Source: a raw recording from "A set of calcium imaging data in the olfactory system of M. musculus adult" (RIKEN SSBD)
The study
The collection holds two-photon GCaMP recordings from living adult mice, of olfactory sensory neurons (cell bodies in the epithelium, axon terminals in the olfactory bulb) and of mitral/tufted cell dendrites in bulb glomeruli. Airflow through the nose was controlled; series vary airflow rate, odor, odor dilution, and periodic versus continuous flow.

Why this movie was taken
It is one trial of many in an airflow-rate series (field anterior3, rate 50, probably mL/min, trial 3; the same field was also filmed at 100 and 200). It shows sensory neuron axon terminals in glomeruli of the bulb. The GCaMP variant is not recorded. Both panels show the same 509 x 509 µm field, 1.99 µm per pixel. Left: fluorescence, fixed contrast. Right: dF/F against the mean of 0-9 s; black no change, red +12%, yellow +32%, white +60% or more, blue -10%, cyan -20%. 104 frames, 0.429 s apart, 0 to 44.2 s. Stimulus times are not recorded; onset near 13 s is inferred from other trials in the series. Frames are a 3-frame running mean, without motion or bleaching correction. The scan is too slow to resolve sniffs, and fast flicker or banding may be aliasing. The trial was not chosen for its content and may be uneventful.

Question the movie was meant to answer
Does nasal airflow at this rate change the calcium signal in sensory neuron terminals, and if so, when and in which parts of the field?

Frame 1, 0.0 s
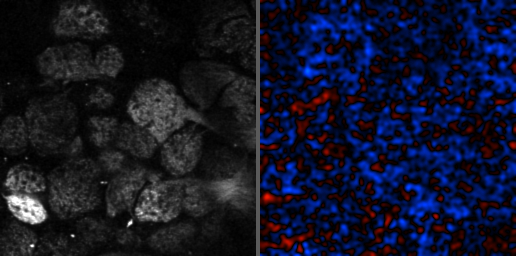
Olfactory sensory neurons send their axons from the nasal epithelium to the bulb, where those expressing the same odorant receptor generally converge on one or a few glomeruli. Here their GCaMP-filled terminals form some two dozen rounded glomeruli, roughly 50-110 µm across, separated by dark gaps where unlabelled periglomerular cells and processes probably lie. Tapering, streaked bundles joining several glomeruli are probably incoming axons of the olfactory nerve layer.

When a sensory neuron fires, spikes open presynaptic calcium channels, GCaMP brightens, and the terminal releases glutamate onto mitral, tufted and periglomerular dendrites. Other work shows that many sensory neurons also respond to mechanical pressure, probably through the cAMP cascade used for odor. The trial asks whether modest airflow drives such input, and into which glomeruli; because each largely represents one receptor type, a response could be patchy.

At present the terminals appear to be at rest. The dF/F map is a fine mottle of small rises and dips, and no glomerulus stands out as a unit, so no coordinated calcium entry is evident. One glomerulus at the lower left is much brighter than its neighbours in raw fluorescence, but without a matching dF/F rise this reflects more indicator or higher resting calcium, not a response.

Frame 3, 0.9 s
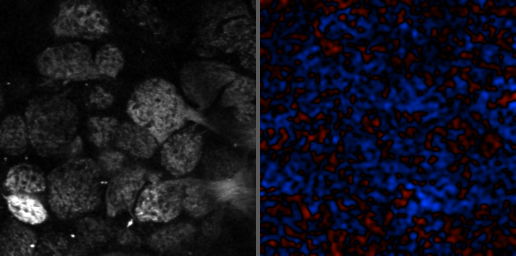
The sensory neuron terminals stay at rest, with no coordinated calcium entry in this first second. Small dF/F rises and dips reshuffle from frame to frame and mostly ignore glomerular borders. A weak rise along the upper edge of a large, dim glomerulus fades within the second; where there is so little indicator, a few photons can produce a fractional change of that size, so it is probably noise rather than a burst of firing.

The coarsely textured, fairly bright glomerulus beside the lower axon bundle stays about 4-5% below its 0-9 s average, with only patches reaching 10%. The small lobe adjoining it and the neighbour above the brightest glomerulus sit 3-4% low as well, and the whole field starts slightly low, so this is unlikely to be a loss of input to one receptor type. A shared breathing-driven fluctuation or small focus shift fits better, and frame averaging exaggerates persistence over so short a time. It is worth checking whether this glomerulus rises before the expected airflow onset.

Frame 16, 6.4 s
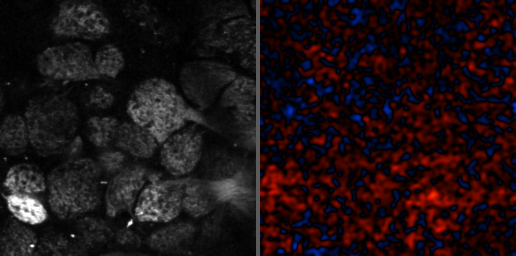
The sensory neuron terminals still show no glomerulus-specific response; instead, the field drifts from slightly below its baseline mean to 1-5% above it, most clearly in the lower half. The rise crosses glomeruli and the gaps between them, so it is hard to explain by one receptor type firing. A slow change in shared resting input could contribute, but so could focus or tissue movement.

The coarse glomerulus beside the lower axon bundle does rise before the expected airflow onset, but only by about 3% overall at 2.6 s, within a broader band and with stronger patches. It then breaks into adjacent gains and losses at 3.4 and 4.7 s, before a more even rise of about 4% at 6.4 s that its neighbours share. Such pairing suggests that its bright, textured neuropil shifts very slightly, so these swings say little about its calcium. Breathing could produce the changing horizontal bands through movement or real rhythmic input, which this slow scan cannot separate. A later airflow response must exceed these fluctuations and follow glomerular borders.

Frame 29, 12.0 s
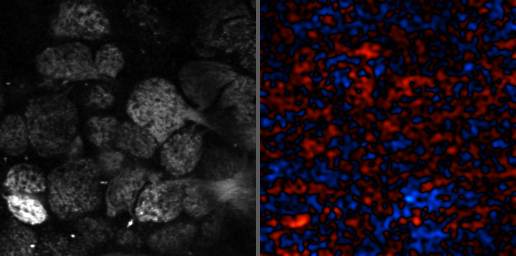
The sensory neuron terminals still show no coordinated calcium entry just before the expected airflow onset. The widespread rise at 6.4 s is gone by 7.3 s, so it was a brief fluctuation rather than the start of a drift; it would fit breathing-related movement or shared input better than a lasting change in resting calcium.

The coarse glomerulus beside the lower axon bundle is more persistent, but the change is small. From 8.2 to 12.0 s it averages 2-4% below baseline, and about 4-7% on the side away from the bundle, with only scattered patches beyond 10%. Less spontaneous firing, or tonic presynaptic inhibition, could lower terminal calcium. However, a dip this uneven, which by 12.0 s reaches the neighbour below, could as easily come from a slight focus shift.

The brightest glomerulus gains about 5-9% at its lower edge at 11.2 and 12.0 s, while its body does not change. Terminals sharing a receptor should respond more evenly, so this rim probably reflects tissue displacement.

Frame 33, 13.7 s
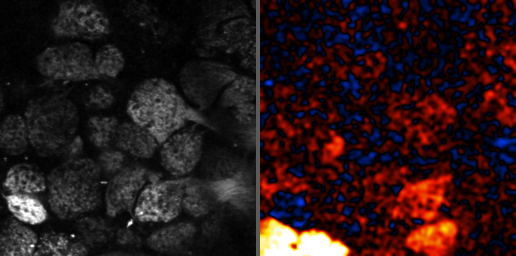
Sensory neuron terminals in particular glomeruli now take up calcium abruptly, so this is the first convincing response, timed with the inferred airflow onset. Two dim, neighbouring glomeruli in the lower left corner still look quiet at 12.9 s, rise clearly at 13.3 s and reach at least 60% over most of their area by 13.7 s. The coarse glomerulus and the one below it swing from 3-7% below baseline to roughly 10% and 20% above it; the small glomerulus beside the large dim one reaches about 15%, and the large bright one upstream only begins to rise. Frame averaging blurs the order and can place the first rise up to a frame early, so larger responses may simply emerge first.

The rises fill glomeruli and stop at their borders, which movement would not easily produce. The same glomeruli rise at the same moment in trials of this field at 100 and 200, which supports a common timed stimulus. Airflow probably makes these receptor-defined neurons fire, by pressure or trace odor; in other work airflow drives the sensory axons of about half of glomeruli, to differing degrees [PMC13116878]. The brightest glomerulus does not join in, so resting brightness does not predict sensitivity.

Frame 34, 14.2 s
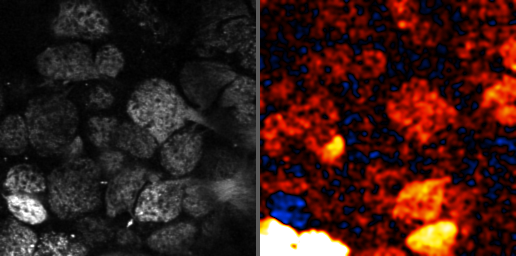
Airflow-evoked calcium entry strengthens and spreads to more receptor-defined glomeruli. The two lower-left glomeruli are now almost uniformly at or above 60%, so further growth there cannot be read. The small glomerulus beside the large dim one and the one below the coarse one reach about 35-40%, the coarse one averages nearly 20%, strongest in its upper part, while the large bright one upstream and the main one at the right edge fill out more weakly, at about 10-16%. These grades probably reflect different sensitivities to flow or trace odor, with spikes and indicator signal still accumulating. The broad axon bundle beside the coarse glomerulus barely changes, consistent with calcium entering mainly at terminals.

The brightest glomerulus instead falls about 5% nearly throughout, having begun to dip at 13.7 s, while its upper neighbour rises by about that much. That border-matched loss suggests less resting input or presynaptic inhibition, although a local focus shift is possible. Inhibition spreading from active neighbours is less certain, because GABA-B control of these terminals is reported to act mostly within a glomerulus [PMC7335155]. If the loss is neural, airflow suppresses some inputs while exciting others.

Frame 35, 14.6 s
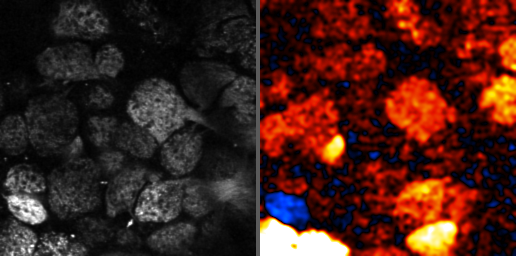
Airflow-driven calcium entry keeps building in most responding terminals, roughly a second after it began. The glomerulus below the coarse one and the small one beside the large dim one climb to about 50%, and the main one at the right edge to nearly 30%. The large bright glomerulus, the large dim one and its lateral neighbour fill in more evenly at about 10-15%. Weak gains also reach the upper field: about 13% in a faintly labelled area at the top, 15% in the right-edge glomerulus above the main one, and 6-9% in the uppermost glomerulus and the pair below it. Several central glomeruli, among them the large one between the brightest and the coarse, stay within about 3% of baseline, so the response is broad but still receptor-selective. Continued firing probably adds calcium faster than it is cleared, although slow indicator binding and frame averaging also stretch the rise. The coarse glomerulus has stopped rising at just under 20%, perhaps through weaker drive or early adaptation.

The brightest glomerulus falls further and more uniformly, to about 10% below baseline, while its upper neighbour stays about 5% above. This favours reduced tonic input or presynaptic inhibition over a local focus shift, but cannot tell those two apart.

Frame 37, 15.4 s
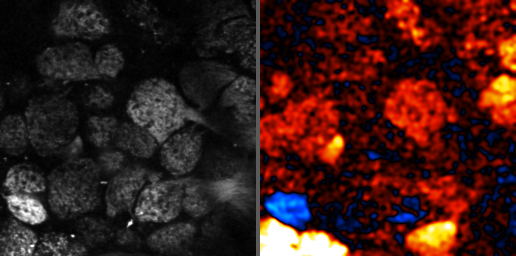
Calcium entry has passed its peak in several responding glomeruli, less than two seconds after onset. The glomerulus below the coarse one and the small one beside the large dim one ease to roughly 35%, and the large bright one to about 11%. The lower-left pair is still mostly at or above 60%, but patches now drop below that. Adaptation of the sensory neurons' transduction channels or GABA- and dopamine-mediated presynaptic inhibition could let clearance outpace entry. The main right-edge glomerulus stays above 30%, so airflow input has probably not simply ended.

The coarse glomerulus falls fastest and unevenly: its lower and outer parts are already about 2% below baseline while its upper part and the side toward the axon bundle stay 7-9% above. Terminals sharing a receptor should adapt together, so this may be two overlapping inputs, or axons and neighbouring terminals blurred into its upper part. The sideways displacement at this time is far too small to produce it, though a focus shift cannot be excluded.

The brightest glomerulus sinks slightly further, to about 13% below baseline, so that loss outlasts the peak elsewhere.

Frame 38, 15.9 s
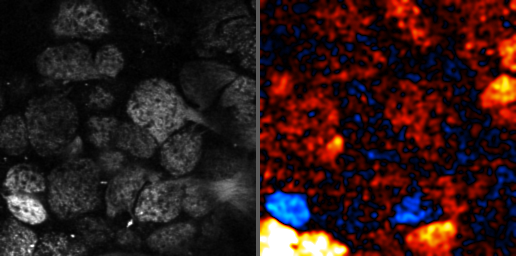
Calcium clearance now outpaces entry in most responding terminals, so the airflow response decays at rates that differ between glomeruli. The large bright glomerulus upstream breaks up from an even 11-15% into patches averaging about 5%. The small one beside the large dim one and the one below the coarse one ease to about 25%. The main right-edge glomerulus keeps an upper zone near 28% while its lower part fades to about 10%, and the lower-left pair stays largely close to 60%. These neurons probably still receive input, while weaker ones adapt or fall under presynaptic inhibition.

The coarse glomerulus now crosses below baseline, averaging about 5% down and 8% in its lower and outer parts, while its upper part has only just lost its gain and the adjoining small lobe stays about 7% above. Only part of it therefore falls below rest, so real suppression and a slight focus change both remain possible. The brightest glomerulus keeps falling, to about 15% below baseline.

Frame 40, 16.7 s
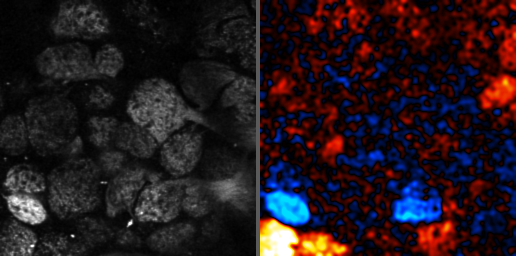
Excitation fades while suppression deepens, so the airflow response is now strongly mixed across receptor-defined inputs. The large bright glomerulus upstream returns to baseline; the small one beside the large dim one, the one below the coarse one and the right-edge one fall to about 11-17%. The lower-left pair separates: the corner glomerulus stays mostly above 50%, while its neighbour drops to roughly 30%, suggesting faster adaptation or weaker sustained drive.

The brightest glomerulus sinks to nearly 20% below baseline, and the coarse one to about 10%, reaching 14% in its lower and outer parts, while its adjoining small lobe stays slightly above baseline. The rest of the field sits at baseline, so neither bleaching nor a field-wide focus change explains these losses, and both probably reflect real calcium loss, although the coarse glomerulus also dipped a few percent before onset. Because suppression grows as neighbours calm, it does not simply track their activity; slow GABA-B or dopamine D2 inhibition could outlast it, or tonic firing may have fallen while calcium and indicator relax slowly.

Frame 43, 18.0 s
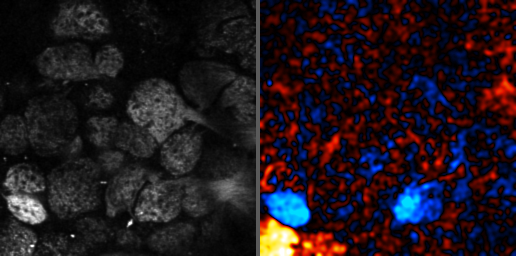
Excitation drains away while the two suppressed inputs hold or deepen, so gains and losses follow separate time courses. The corner glomerulus comes off its ceiling to about 45%, and its neighbour falls to about 15%. The right-edge glomerulus eases to about 11%, and the one below the coarse one is back to baseline. Clearance by pumps and exchangers now probably exceeds the calcium their remaining firing admits.

The brightest glomerulus levels off at 17-18% below baseline, while the coarse one fills its outline more completely, averaging about 14% down and nearly 20% on the side away from the axon bundle. The brightest glomerulus was never excited, so its suppression cannot be an aftereffect of excitation. These two inputs may have more tonic firing to lose, or stronger presynaptic inhibition. Thin gains and losses along other borders point to a sideways displacement of less than half a micrometre, enough for those rims but not for losses this deep. The rest of the field stays near baseline, so it cannot explain them either; a focus change confined to these glomeruli is harder to exclude.

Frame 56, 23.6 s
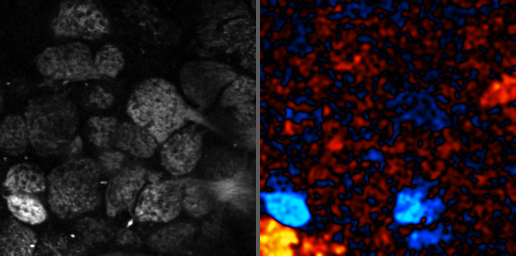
The airflow response settles into a slow phase, in which some inputs stay active while others fall below their resting level. The corner glomerulus declines gradually to about 30%, while its neighbour holds near 12-17% and the right-edge glomerulus near 8-12%. GCaMP usually relaxes within a few seconds, so these plateaus probably reflect continued firing, most likely under continuing airflow.

The brightest glomerulus stays 17-19% and the coarse one 11-14% below baseline without recovering, which points to a sustained loss of tonic input or lasting presynaptic inhibition.

The glomerulus below the coarse one, once excited to nearly 50%, now sinks to about 7% below baseline, so in this input excitation does turn into loss. The large bright one upstream dips only 2-3%. Adaptation, afterhyperpolarization or delayed inhibition could produce the reversal; slight local focus drift may contribute, but bleaching should have lowered the other glomeruli too, and most stay at baseline.

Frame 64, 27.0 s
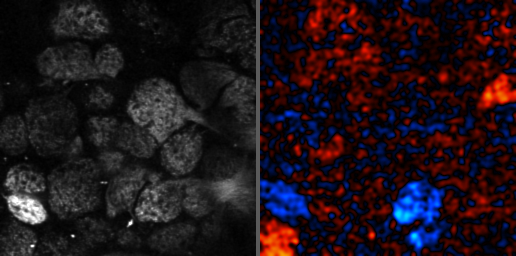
The airflow response begins to unwind in the lower-left glomeruli, with excitation and suppression receding together. The corner glomerulus's neighbour drops from about 13% to 3% between 23.6 and 24.5 s, and the corner glomerulus itself falls to 14% by 27.0 s. Shortly after 24 s, calcium in the brightest glomerulus starts recovering from nearly 20% below baseline to about 7% below. This joint change, some 10-11 s after onset, probably marks the end of the airflow: evoked firing stops while tonic input returns or presynaptic inhibition lifts. Trials of the same field at 100 and 200 fall off at the same moment, as a shared stimulus timetable would predict. A local focus shift could add to it, since the loss briefly spills into the upper neighbour at 24.9 s.

Other inputs do not follow. The right-edge glomerulus holds at about 12-15%, and the coarse glomerulus eases only from about 13% to 10% below baseline, with the one below it 5-8% down. The two main suppressed inputs thus part company, so one shared inhibitory signal is unlikely to explain both; slow recovery, or drift in the coarse glomerulus, remains possible.

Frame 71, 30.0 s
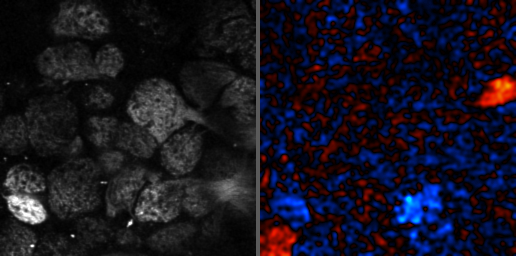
The response keeps unwinding unevenly, while one input stays active. Calcium in the corner glomerulus eases from about 14% to 8%, and the small glomerulus beside the large dim one falls from about 6% to 2%, so evoked firing there is nearly over. The right-edge glomerulus instead rises slightly to about 18%, even as the surrounding field slips about 1% below baseline. That contrast argues for continued firing in its sensory neurons rather than drift. In trials of the same field at 100 and 200 this glomerulus also outlasts the drop near 24 s, so its activity is probably a slow aftereffect and not a sign that airflow continues.

The brightest glomerulus comes close to baseline by 28.3 s, then falls back to about 6% below from 29.2 s. Shared loss, whether reduced input or focus, may explain part of this relapse.

The coarse glomerulus remains about 10% below baseline, patchily and more so away from the axon bundle, without real recovery, while the one below it eases to about 3% below.

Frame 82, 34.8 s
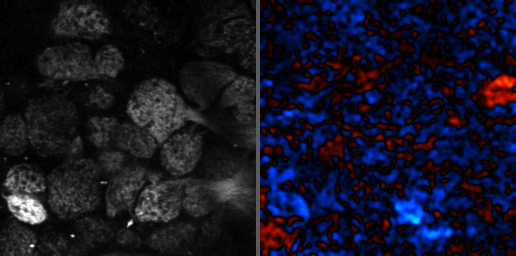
The airflow response persists as a small residue, with one input still excited and one clearly below its resting level. The right-edge glomerulus eases from about 18% to 10%, through both a brief fieldwide gain near 32.6 s and a loss by 34.8 s, so its sensory neurons probably still fire, but less. The corner glomerulus slips to about 3-5% and becomes patchy as evoked firing dies away.

The coarse glomerulus reaches about 12% below baseline at 31.7 s, stays low while the surrounding field brightens, then thins to 7-8% below from 33.9 s, keeping a deeper patch away from the axon bundle. Its partial independence from the shared swings favours a local cause, either lasting presynaptic inhibition or lost tonic input, or a local focus change. The glomerulus below, which had come within about 3% of baseline, dips again to 9% below.

The brightest glomerulus comes within about 2% of baseline around 32 s and returns to 5-6% below as the field and its upper neighbour dim, so shared focus or breathing effects probably contribute to its relapses.

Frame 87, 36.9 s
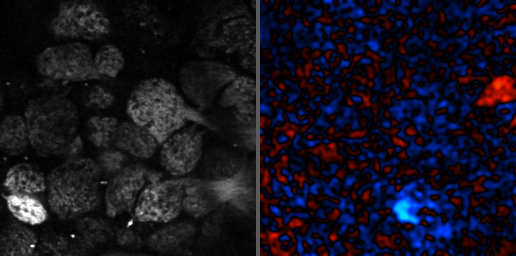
The airflow response has nearly run out in the lower-left inputs, while one input stays excited and one stays low. Calcium in the brightest glomerulus climbs from about 6% to 2% below baseline by 36.9 s, as tonic firing returns or presynaptic inhibition lifts; earlier returns did not last, so only part of this may be neural. The corner glomerulus keeps only about 2%, so little evoked firing remains there.

The right-edge glomerulus holds near 10%, which fits weak continued firing in one receptor-defined population.

The coarse glomerulus diverges within itself: the side away from the axon bundle deepens to about 15% below baseline, while the side toward it stays only about 4% below. Terminals sharing a receptor should recover together, so the change at this moment is partly something else, perhaps a local focus change or overlap of two inputs; sideways displacement is too small to account for it. The glomerulus below keeps a shifting dip of about 5%.

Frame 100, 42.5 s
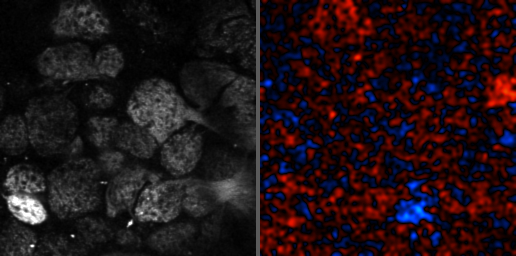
The airflow response is now reduced to two lasting changes in opposite directions. The right-edge glomerulus stays at about 9-12% through the field's fluctuations, nearly 30 s after onset. This is far longer than GCaMP decay, so its sensory neurons probably keep firing, although a lasting local shift cannot be excluded.

The coarse glomerulus eases from about 7-9% to 6% below baseline, and its side away from the axon bundle recovers from about 15% to 6% below. Returning tonic input or fading presynaptic inhibition may contribute, but the whole field also brightens by 2-3% by 42.5 s, so part of this recovery is shared. The glomerulus below returns to baseline, and the corner glomerulus no longer stands out.

The brightest glomerulus dips by only about 4% at 38.6-39.5 s, then recovers as its upper neighbour briefly gains about 5%. This pairing suggests movement. The uppermost glomerulus gains about 5% from 42.5 s together with the field, too little and too late to call a response.

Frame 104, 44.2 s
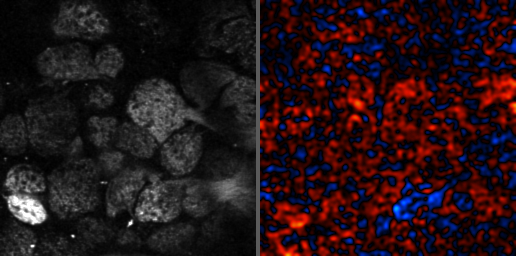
The sensory neuron terminals end the trial close to rest, with little airflow-evoked calcium signal left. The right-edge glomerulus still sits near 9%, about 31 s after onset, but its gain becomes less even by 44.2 s while the field around it rises a few percent, so continued firing is likely rather than certain. The coarse glomerulus is only about 3% below baseline as a whole, with the remaining loss of about 6% on the side away from the axon bundle, so its long suppression has nearly lifted, helped by the shared brightening.

The uppermost glomerulus loses its gain after 43.3 s while weak gains appear lower, in the small glomerulus beneath the upper pair and the large bright one. This downward-moving band and the gain strongest along the brightest glomerulus's lower rim probably reflect breathing-related movement, not new input.

Overall, airflow probably excited selected receptor-defined inputs from about 13.3 s, most strongly in the lower-left pair, and probably suppressed the brightest one. Both effects began to recede near 24 s, when the airflow probably stopped. One trial cannot separate mechanical drive from trace odor.

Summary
Olfactory sensory neurons expressing the same receptor generally converge their axons on one or a few glomeruli, so GCaMP in the terminals reports presynaptic calcium roughly receptor type by receptor type. Until about 13 s, these terminals showed only fluctuations of a few percent, shared across glomeruli or uneven within them, probably from breathing, movement or noise.

From 13.3 s, selected glomeruli took up calcium. The lower-left pair reached at least 60% by 13.7 s; two others peaked near 50%, the right edge near 30%, and many, including several in the upper field, at about 6-20% by 15.0 s. Most then fell to half their peak by 15.9-16.7 s, probably through adaptation, presynaptic inhibition and calcium clearance. The corner glomerulus decayed over some 20 s, while the right-edge one stayed near 8-18% from about 17 s to the end.

The brightest glomerulus fell from 13.7 s to nearly 20% below baseline by 16.7 s, then recovered unsteadily from about 24 s, as the lower-left excitation also dropped. The coarse glomerulus rose briefly, fell to about 14% below and recovered only slowly. By 44.2 s most terminals were near rest, and the field had not bleached noticeably.

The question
Yes for timing and place; the cause is probable. Terminal calcium changes abruptly near the inferred airflow onset, and the border-matched pattern is hard to explain by movement, since sideways displacement stayed below about 0.6 µm. Frames from 13.3 to 15.0 s show excitation, strongest in the lower-left pair, then the small glomerulus beside the large dim one, the one below the coarse one and the right edge, and weaker in the coarse one, the large bright one, the large dim one, its lateral neighbour and parts of the upper field. Several central glomeruli stay within a few percent. Frames from 14.2 to 23.6 s show suppression of the brightest glomerulus.

One trial each at 100 and 200 shows the same strongly excited glomeruli, the same suppressed one, the same onset and a common drop near 24 s, so airflow probably lasted about 10-11 s. The early peaks are similar, but at 200 excitation is held until that drop instead of fading within seconds. Single trials cannot establish this rate dependence. Stimulus times are unrecorded, and mechanical drive cannot be separated from trace odor.

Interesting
1. The brightest glomerulus loses calcium as others gain it, and does so again at 100 and 200. Its high resting signal may reflect tonic firing that airflow reduces, or bulb interneurons may inhibit its terminals; more indicator could also explain the brightness. Sensory neurons fire spontaneously, at rates that differ by receptor [PMC13116878], so there can be calcium to lose; GABA-B inhibition of these terminals is reported as largely intraglomerular [PMC7335155], which makes simple lateral inhibition less likely. Suppression is well supported, its mechanism uncertain. Block GABA-B and D2 receptors, and image cell bodies in the epithelium, where bulb circuits cannot act.

2. The lower-left neighbours rise together but part by 16.7 s, and the right-edge glomerulus outlasts both, staying above baseline well after the drop near 24 s in all three trials. Receptor types may adapt differently, differ in sustained drive or keep firing after airflow. The difference in decay is clear, though saturation hides the pair's peaks. Vary airflow duration with recorded valve times and charcoal-filtered air.

3. The glomerulus below the coarse one rises to about 50%, then sinks 7-8% below baseline by 24 s, and the coarse one reverses more deeply. Delayed inhibition or afterhyperpolarization could reverse their responses. At 100 the coarse one also goes about 10% below baseline, while at 200 it stays excited until about 24 s, so reversal may depend on how strong the drive is; confidence is low because local focus drift remains possible. Repeat at all rates, alongside no-flow trials and a calcium-insensitive reference label.

